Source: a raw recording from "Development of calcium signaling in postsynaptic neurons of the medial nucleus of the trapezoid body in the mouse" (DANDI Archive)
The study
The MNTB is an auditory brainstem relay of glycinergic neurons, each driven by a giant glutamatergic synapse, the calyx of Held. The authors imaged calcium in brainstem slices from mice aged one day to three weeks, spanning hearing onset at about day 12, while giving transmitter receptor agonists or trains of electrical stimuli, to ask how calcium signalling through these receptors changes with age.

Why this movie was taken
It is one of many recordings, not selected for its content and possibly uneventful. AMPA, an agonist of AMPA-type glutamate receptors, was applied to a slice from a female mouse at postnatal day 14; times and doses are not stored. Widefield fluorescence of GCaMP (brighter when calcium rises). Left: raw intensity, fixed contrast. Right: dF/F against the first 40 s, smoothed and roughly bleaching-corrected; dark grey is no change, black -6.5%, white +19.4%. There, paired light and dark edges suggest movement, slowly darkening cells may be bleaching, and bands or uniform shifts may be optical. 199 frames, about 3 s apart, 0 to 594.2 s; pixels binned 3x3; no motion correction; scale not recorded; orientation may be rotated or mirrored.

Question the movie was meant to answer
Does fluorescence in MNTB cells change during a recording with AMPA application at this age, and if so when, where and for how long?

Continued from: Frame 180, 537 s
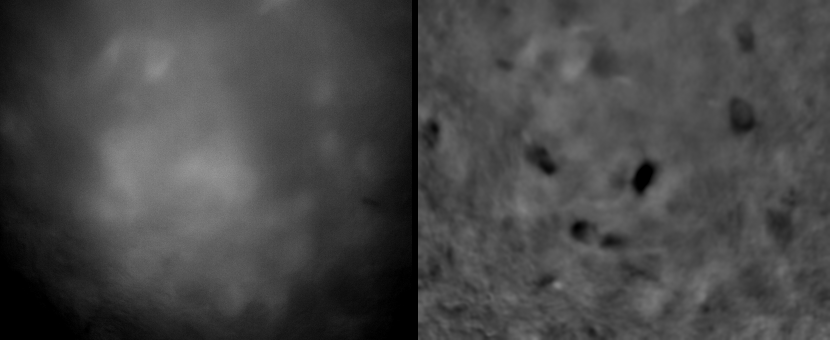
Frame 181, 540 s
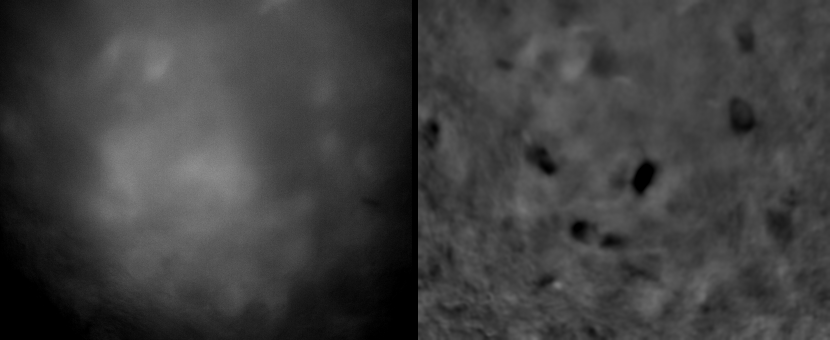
The MNTB cells stay in their quiet late state from 537 to 540 s, with no calcium rise and no loss of signal confined to one cell. The brightest soma, the lower pair and the cell that collapsed by 351 s keep their shapes and their contrast with the tissue, so neither renewed AMPA-driven entry nor tissue movement is evident.

Somata and neuropil dim together by about 1%. Calcium clearance would hardly act equally on cells and neuropil within one 3 s step, and similar earlier drops partly reversed, so illumination flicker is the likelier cause. The tissue now sits only about 0.5% above its starting level, less than the flicker itself. If it stays there, the shared elevation is nearly gone, but this single step cannot show recovery from AMPA.

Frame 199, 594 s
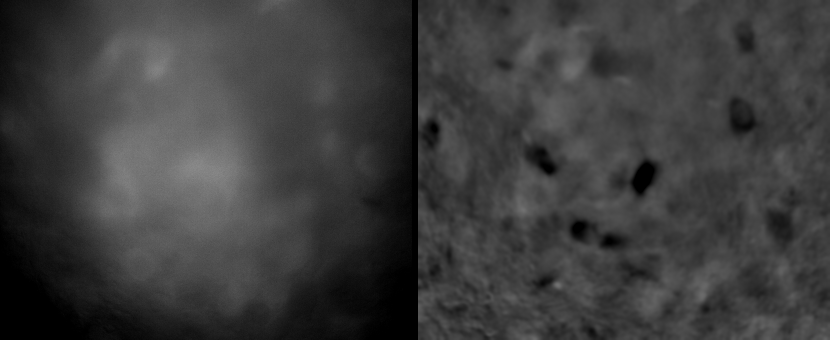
The MNTB cells end the recording in the same quiet state, with no new calcium rise and no abrupt loss of signal from 540 to 594 s. The sources that faded by 351 and 438 s never rebound. One member of the lower pair darkens slightly, slowly and without changing outline, so bleaching, slight defocus or slow calcium clearance could each explain it.

Somata and neuropil brighten a little by 546 to 558 s, then settle at their starting level, within about 0.5%, from 570 s on. The raw fluorescence returns there too, so the bleaching correction does not create the recovery. The shared elevation is therefore gone, which suits slow recovery from AMPA, though any bleaching could hide a small remainder.

Over the whole movie, the best evidence for an AMPA response is the pair of cell-specific rises that emerge at 168 to 174 s and peak over their surroundings at about 192 to 198 s, on top of a tissue-wide rise that sweeps across the field from about 147 s. Without the application time, and with focus drifting, that link remains probable rather than shown. The neuron with the dim nucleus responded and then vanished at 327 to 351 s, which points to injury rather than simple recovery.

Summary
MNTB principal neurons normally receive glutamate from a calyx of Held. Applied AMPA bypasses the calyx, and calcium can enter through AMPA receptors or through voltage-gated channels opened by depolarization, then be cleared by pumps, exchangers and buffers. The cells showed no clear response through 138 s, although focus drifted from about 40 s and a diffuse patch below the lower pair brightened near 100 s. From about 147 s somata and neuropil rose together, one side of the field several seconds before the other, reaching about 6% at 174 s and a plateau near 14% from about 213 to 246 s. Two somata began to break away at 168 to 174 s: the neuron with the dim nucleus and the round member of the lower pair. Their lead over the tissue peaked at about 192 to 198 s; the first reached about 17% at 204 s, against about 12% around it. The pair member lost its lead by about 228 s, the other faded slowly. The dim-nucleus neuron then vanished at 327 to 351 s while its immediate neighbours stayed, and the source below the pair faded at about 402 to 440 s. The tissue returned to its starting level by about 570 s, in raw fluorescence as well, while most somata sharp at the start ended blurred and darker.

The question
The movie answers this mostly. Fluorescence does change: a tissue-wide rise begins near 147 s, plateaus at 213 to 246 s and decays over the next five to six minutes. Cell-specific rises are clear in two somata, from about 171 s to about 228 s in the pair member and to about 327 s in the dim-nucleus neuron (clearest at 183 to 204 s). An AMPA response is probable. Field-wide rises also begin at about 150 to 200 s in three other AMPA recordings of the study, and at about 200 s in an NMDA recording from the same mouse, and here the rise sweeps across the field, so a change in illumination is an unlikely cause. Part of the shared signal may still be light scatter or autofluorescence rather than calcium, drift makes amplitudes unreliable, and without a stored application time AMPA cannot be shown to be the cause. The field-wide steps of about 1% at 45, 276, 387 and 468 s are probably illumination flicker.

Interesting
1. One clear responder had a dim nucleus, as in a healthy cell that keeps GCaMP out of it, while the two bright, filled somata rose less than the haze around them. In acute neonatal cortical slices, GCaMP-filled neurons did not join evoked activity (PMC11232372), so filled MNTB cells may be injured rather than lacking receptors. Confidence is low to moderate, because haze and defocus lower the contrast of bright cells. Two-photon stacks with a membrane-integrity dye before AMPA would test it; blockers of calcium-permeable AMPA receptors or of calcium channels would show the route of entry in the responders.

2. The dim-nucleus neuron disappeared in about 24 s. Its excess over the tissue, 3.5% at rest, fell to about 1% by 351 s and about 0.4% by 387 s, while cells one diameter away did not change. Clearance to resting calcium or a focus shift would not do this, so loss of GCaMP from a dying cell is probable. The source below the pair faded about 80 s later, more slowly, and its cause is less certain. A calcium-insensitive co-label and a membrane-integrity dye would test both.

3. The initially sharp somata blurred and did not recover. Drift began before the shared rise and shows no step at it, so ordinary movement is likelier here. However, two other recordings, one AMPA and one NMDA, lost sharpness just as their fluorescence rose, which would suit ion and water entry swelling the tissue. Confidence in swelling is low. Tracking tissue depth in vehicle, AMPA and AMPA plus an AMPA-receptor antagonist would test it.

